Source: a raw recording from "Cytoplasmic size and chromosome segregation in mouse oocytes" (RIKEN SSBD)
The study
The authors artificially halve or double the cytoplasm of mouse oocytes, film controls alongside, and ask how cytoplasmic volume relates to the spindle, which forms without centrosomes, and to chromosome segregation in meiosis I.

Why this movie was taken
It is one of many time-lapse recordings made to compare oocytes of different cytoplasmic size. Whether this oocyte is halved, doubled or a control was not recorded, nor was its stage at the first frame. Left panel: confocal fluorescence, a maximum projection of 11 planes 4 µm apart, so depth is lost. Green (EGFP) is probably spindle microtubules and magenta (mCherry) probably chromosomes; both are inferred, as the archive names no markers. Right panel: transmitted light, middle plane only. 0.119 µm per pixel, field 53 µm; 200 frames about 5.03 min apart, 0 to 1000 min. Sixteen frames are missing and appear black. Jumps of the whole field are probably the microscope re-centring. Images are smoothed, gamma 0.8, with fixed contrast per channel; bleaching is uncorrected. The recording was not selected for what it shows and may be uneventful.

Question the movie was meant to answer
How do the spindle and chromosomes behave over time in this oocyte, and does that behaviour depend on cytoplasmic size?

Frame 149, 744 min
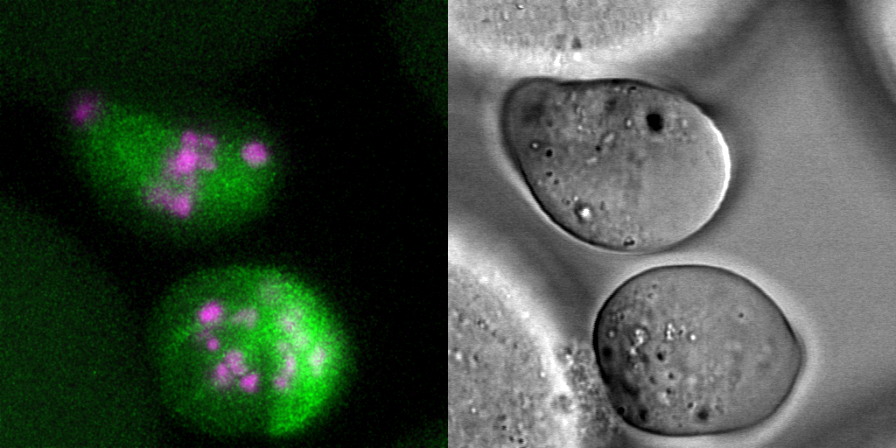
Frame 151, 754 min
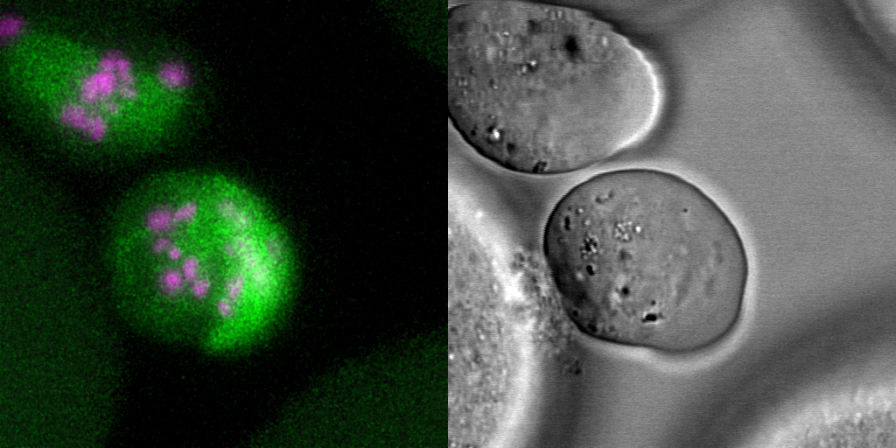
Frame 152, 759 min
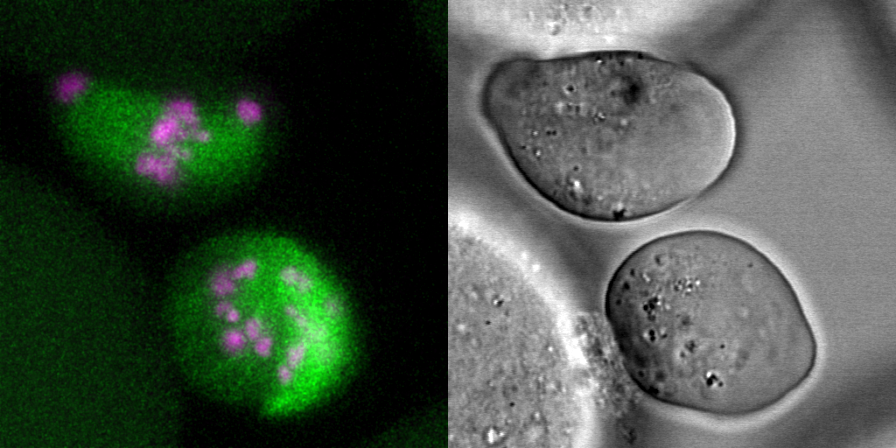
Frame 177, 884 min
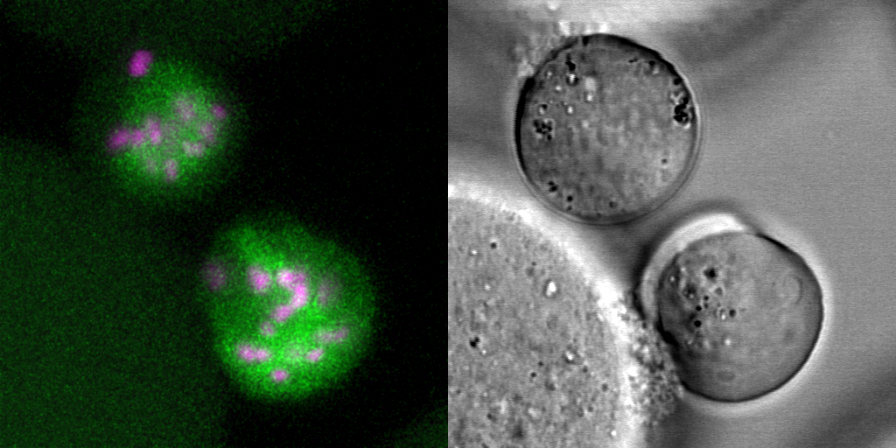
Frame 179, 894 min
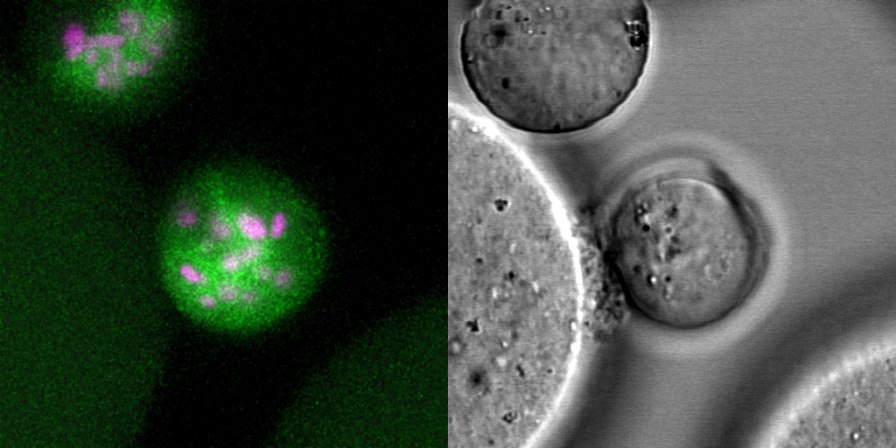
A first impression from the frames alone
Two chromosome bodies held on opposite sides of a central plate, beyond the ends of a spindle-like array, for more than four hours. Seen: a band crosses the middle of a curved microtubule-marker mass, with one body beyond each tip at 744–799 min and again at 960–1000 min. In the later side view the arrangement is strikingly symmetric, each body about 11 µm from the band. Between these views the layout foreshortens and returns, which fits rolling of a persistent structure. Established: chromosomes at poles can be syntelic or monotelic, and need plus-end motors and error correction to congress. Inference: the small cell can build and hold a spindle but cannot rescue pole-stranded chromosomes, whereas its sister oocyte brought a similar outlier to the plate within about 20 min at 251–271 min in meiosis I. The near-equal positions also allow a less expected possibility, that the two bodies are separated partners (a split dyad) that left toward opposite poles while the other chromosomes stayed aligned.

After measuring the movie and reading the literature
One chromosome stranded; its opposite partner may change
In one cast-off small cell next to a mouse egg, one chromosome stayed outside the spindle for nearly five hours, while the stray chromosome on the opposite side was probably, but not provably, a different one later on.

What would decide this case, following chromosomes in depth, cannot be done: the recording is a maximum projection of planes 4 um apart. All exchange claims below are therefore provisional, and they concern one cell.

After meiosis I the followed oocyte cast off a polar body. Attribution rests on continuity through frames where it is partly out of view, so it is probable. This small cell holds condensed chromosomes on a bent green array for hours. The markers are likely EGFP-Map4 and H2B-mCherry, used together in PMC12457643.

The striking picture is real. At frames 149-170 and 190-200 a chromosome band crosses the array with one body towards each end, within the cell outline. One body, P1, persists from 143 to 200, about 287 min, apart from missing frames and brief exits at the field edge. It lies outside the green. The early right body, P2, overlies fairly bright green at 156-166, so "beyond the end" is too strong for it.

That the same two bodies are held throughout is doubtful. P2 merges with the cluster in projection from frame 171. A third body, N, at the band's lower-left end, coexists with P2 in 21 of 21 measured frames (150-178), 9.6-13.4 um away, and its track leads to the late left outlier. Calling the late outlier P2 would demand about 13 um in 10 min, against at most 2.5 um per measured interval in 160-178.

Some measurements go against exchange. P1-N shortens along with P1-P2, the cell rounds up, and two blobs lie close together on the left at 178, just before a frame without P1. Projection of a rolling cell with three off-plate chromosomes could produce the same pictures. Without a depth limit, a rigid model with the later P1-N length fits 160-178 almost as well (0.22 against 0.16 um). With depth limits of 12, 16 and 20 um it fits worse (1.82 against 0.65, 0.62 against 0.20, 0.34 against 0.18 um). I favour exchange but do not exclude rolling.

A split dyad is poorly supported: in sharp frames outliers match or exceed the cluster-blob median, although overlap and focus limit that comparison. Failure to rescue polar chromosomes fits P1 only; attachment and mechanism were not imaged.

None of 3 other movies repeats the layout: one polar body leaves view, one degenerates, one elongates and cleaves.

The nearest paper opened, PMC9101661, already describes polar chromosomes that persist or return to the pole in mitosis. Only the polar-body setting is left as possibly new, and the source paper's full text was unavailable.

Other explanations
1. Rigid spindle with three off-plate chromosomes, rolling so that each view shows a different pair (about 28%). For: the cell rounds up at 174-178 and elongates again; P1-P2 and P1-N both shorten; the unbounded rigid fit is good. Against: P1 stays about 9-10 um from N while P2 merges; the fit needs a large depth offset.
2. One persistent pair that foreshortens and returns, as first written (about 12%). Against: P2 and N coexist in 21 of 21 measured frames; it needs an approximately 13-um jump and a swap with N at 178-180. Not excluded, because frame 179 lacks P1 and two blobs lie close together at 178.
3. Split dyad, partners at opposite poles (about 3%). Against: no outlier is near half the cluster-blob median in sharp frames, and the opposite body probably changes.
4. Debris or bodies outside the cell (about 2%). Against: within the outline in the middle plane; brightness and size like chromosome blobs.
"The small cell cannot rescue polar chromosomes" fits P1 alone. Comparison with the oocyte in meiosis I is confounded by stage.

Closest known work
Nearest opened: PMC9101661 (passages), review of polar chromosomes, mostly mitosis. Same: chromosomes behind the pole align late, may persist, and may go back to the pole from the plate. Different: centrosomal cells. Left as new: only the setting, an extruded first polar body.
PMC12457643 (passages): Kif11-deficient mouse oocytes with spatially varying biorientation failure in meiosis I; it uses EGFP-Map4 and H2B-mCherry, supporting the marker guess. Different: mutant oocytes; no polar-body spindle in the passages read.
PMC8586017 (opening only): CENP-V loss, misaligned chromosomes in mouse oocytes.
PMC5454377 (opening only): premature sister separation in meiosis II oocytes.
No paper found followed single chromosomes on a first-polar-body spindle (searches 7, 25, 31, 36, 37); the index is limited, so this is weak evidence.

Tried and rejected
Paired brightness ratios of the two outliers as a split-dyad test: they run 0.60-1.81 (early) and 0.84-2.30 (late) with focus, so they were replaced by sharp-frame comparison with cluster blobs. An unbounded rigid fit across 160-192 went degenerate (arms of about 350 um) and was discarded. Chromosome count: only about 8-11 blobs besides P1 resolve in 171-181, where 20 dyads are expected. A check failed (missing module). Not run: automatic linking without hand assignment; depth-resolved tracking is impossible here.

